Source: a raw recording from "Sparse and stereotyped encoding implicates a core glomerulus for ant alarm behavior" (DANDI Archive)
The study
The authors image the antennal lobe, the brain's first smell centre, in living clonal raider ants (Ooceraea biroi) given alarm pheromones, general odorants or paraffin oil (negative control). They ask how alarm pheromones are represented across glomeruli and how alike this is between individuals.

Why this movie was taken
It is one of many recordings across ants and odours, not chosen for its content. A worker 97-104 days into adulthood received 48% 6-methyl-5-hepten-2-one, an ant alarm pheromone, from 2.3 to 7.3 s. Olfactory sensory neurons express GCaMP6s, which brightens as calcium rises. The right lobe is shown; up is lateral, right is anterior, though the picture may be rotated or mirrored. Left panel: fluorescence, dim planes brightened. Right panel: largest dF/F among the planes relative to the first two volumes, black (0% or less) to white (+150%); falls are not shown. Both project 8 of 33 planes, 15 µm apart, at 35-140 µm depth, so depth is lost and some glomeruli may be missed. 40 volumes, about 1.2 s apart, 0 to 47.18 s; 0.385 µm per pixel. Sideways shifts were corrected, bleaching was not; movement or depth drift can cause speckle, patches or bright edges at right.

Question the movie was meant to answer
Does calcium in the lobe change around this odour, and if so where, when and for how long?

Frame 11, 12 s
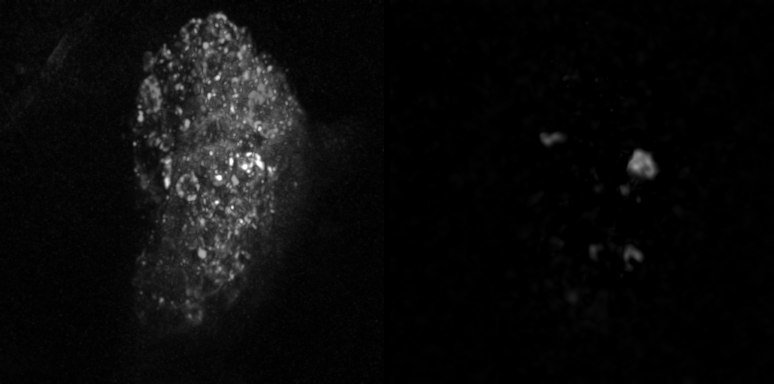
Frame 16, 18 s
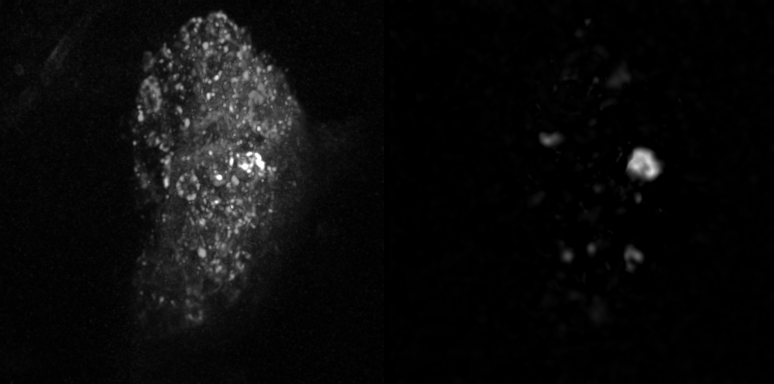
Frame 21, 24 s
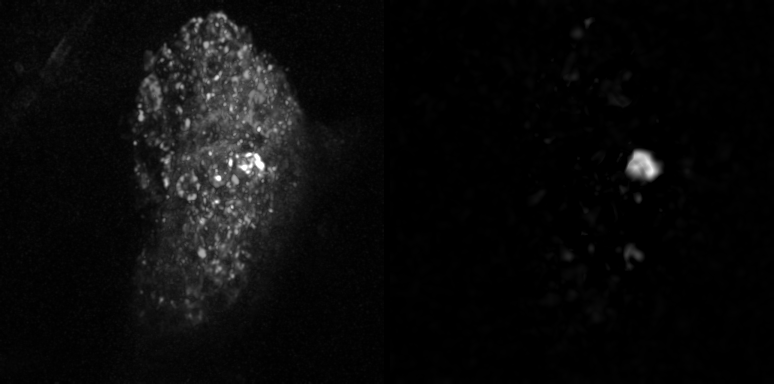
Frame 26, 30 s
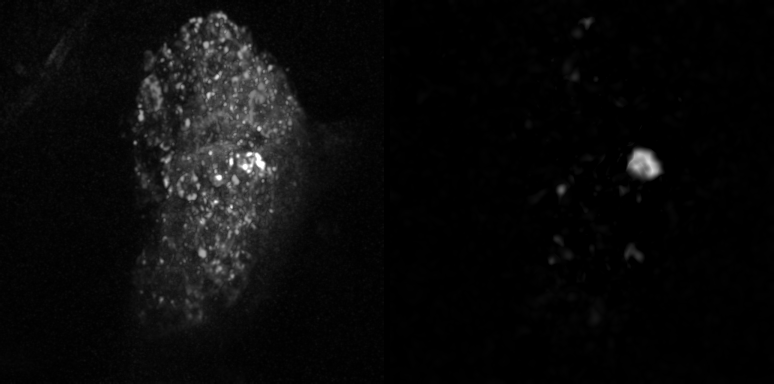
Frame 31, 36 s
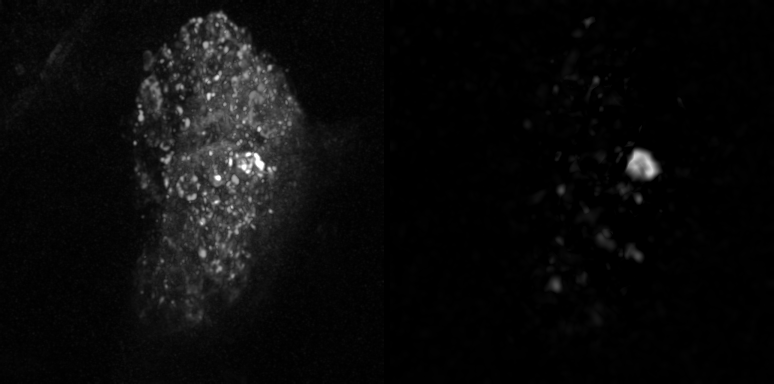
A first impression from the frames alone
Sensory-terminal calcium holds a near-maximal plateau for almost 40 s after a 5 s alarm-pheromone pulse. Seen: the response starts at about 8 s, is full by 18-19 s and shows no decline by 47 s, while raw fluorescence at the same place stays high. It survives the 38 s moment when fine flecks vanish across the lobe. The notes report the same time course in a second trial of this ketone. Established: GCaMP6s normally decays within seconds once firing stops. Inference: the receptor neurons keep firing (lingering ketone, slow unbinding or self-sustained firing), or terminal calcium has moved to a new level. Weaker sites fade under the same delivery, so persistence seems specific to this input. It could act as a short-lived alarm trace at the first synapse. Indicator saturation could hide a slow decline.

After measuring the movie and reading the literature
Alarm scent signal lasts to end of recording
In 3 of 3 readable recordings from two ants, nerve endings in one smell-processing unit of the brain kept brightening for over ten seconds after a 5-second puff of strong alarm scent and stayed bright to the end at 47 seconds, but whether scent simply lingered at the antenna was not tested.

The decisive tests could not be run: nobody measured odour at the antenna in these data, and no clean-air flush, oil trial or dose-matched odour was available. What follows establishes a signal, not its cause.

A glomerulus collects axons of sensory neurons that share a receptor. In one glomerulus of a clonal raider ant, calcium fluorescence began rising at 8.5 s after a 5 s puff of 48% alarm ketone, reached 90% of plateau at 18 s and stayed about twice baseline until 47 s once lobe-wide fading was removed. Uncorrected dF/F sags to 0.90 of its peak level. The lobe drifted in depth (texture correlation 0.99 to 0.78), but texture inside the glomerulus stayed 0.89-0.99, and the two panels, which handle the projection differently, agree on timing.

The plateau occurs in 3 of 4 ketone movies, that is 3 of 3 that can be read, from two ants. The fourth, a 141 s recording from a third ant, jumps between depths and cannot show whether the signal lasts minutes. In 2 of 2 movies of other odours strong sites decayed to 2-14% of peak, but these were at 3%, so odour and dose are confounded. In the same ant, hexanol used a different glomerulus; at the ketone glomerulus there was no clear response in depth-matched frames.

The first reader argued that weaker sites fade, making persistence specific to one input. Counting does not support this: 6 of 7 other early-responding sites in the three ketone movies kept at least half of their signal, and the one that faded ended below baseline, as drift might cause. Broad persistence and a climb continuing 11-18 s past nominal valve closure fit ketone lingering at the antenna. Against a purely mechanical explanation, the same ant's hexanol site reached 90% by 8.5 s, though clipped; any smear must depend on compound or dose. That also leaves room for slow receptors: fly neurons without SNMP1 start slowly and hardly decline for 20 s. A self-sustained alarm memory is least likely, because both ketone trials in this ant began from similar low baselines.

The nearest paper opened, PMC11265976, treats frames 9-14 as peak and reports slower decline to another ketone in old ants. The source paper was not accessible and probably plots these traces, so novelty is unproven. I judge lingering ketone most likely (about 60%).

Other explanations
1) Slow receptor on/off kinetics or slow perireceptor clearance: about 25%. FOR: ketone rises slowly while hexanol rises fast in the same ant; fly neurons lacking SNMP1 are slow on and off (PMC4177743). AGAINST: persistence at 6 of 7 other sites is not input-specific; odour and dose (48% vs 3%) are confounded.
2) Self-sustained firing or terminal excitation, an 'alarm trace': about 7%. FOR: flat plateau. AGAINST: graded climb; both ketone trials of this ant start from similar low glomerulus/lobe ratios (1.37, 1.46; plateau 2.67, 2.63), so it resets (interval unknown).
3) Indicator saturation or buffering flattening a slow decay: about 5% alone, likely contributory. AGAINST: dF/F about 1 here, while the hexanol site exceeds 1.8 and falls again.
4) Drift, bleaching, clipping or projection: about 3%. Against: texture stability, repeats, agreement of both panels.

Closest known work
NEAREST, PMC11265976 (opened): same lab, species and indicator. Same: late peaks; 3-hexanone responses in PGb 'declined more slowly' in old ants. Differs: no non-decaying plateau to this ketone in the passages read. Left as new, at most: this ketone's slow climb and lack of decay over 40 s in 2 ants, and the source paper may already plot that.
PMC4177743 (opened): slow rise and almost no decline 20 s after a puff, but in snmp1-mutant fly neurons; wild type halves in about 1 s.
PMC5960692 (opened): fly ORN axons include 'prolonged' calcium responses with PID-checked pulses; most return to baseline within a 20 s recording, and post-odour ORN patterns did not predict odour identity.
PMC2841603 (opened): carpenter ant projection neurons, slow return over several seconds, some prolonged tonic responses.
PMC4994068 (search abstract only): sustained peripheral OSN responses to intense odour.

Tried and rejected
First reader's 'weaker sites fade, so persistence is specific to this input': not supported, 6 of 7 others persist.
My own first reading that the whole rig smears odour: narrowed, since hexanol reaches t90 at 8.5 s.
Drift, bleaching, clipping, duplicate frames as the source: rejected.
141 s movie as a 2-min test: rejected; its late site shows nothing until about 32 s and then ranges 1.4-3.0 times baseline, being low in frames more like the baseline depth; last such frame 1.48 at 137 s, the other candidate returns to baseline.
Hexanol at the ketone glomerulus (registration r=0.74): dF/F panel reaches 28% and lobe-normalised F 0.24 in depth-shifted frames, but F is -0.09 to 0.13 in the 12 post-odour-onset frames closest to baseline depth. No clear response, but a small one is not excluded.
Permanent new calcium level: rejected by baseline ratios.
Cross-ant glomerulus identity: not established (r=0.31).

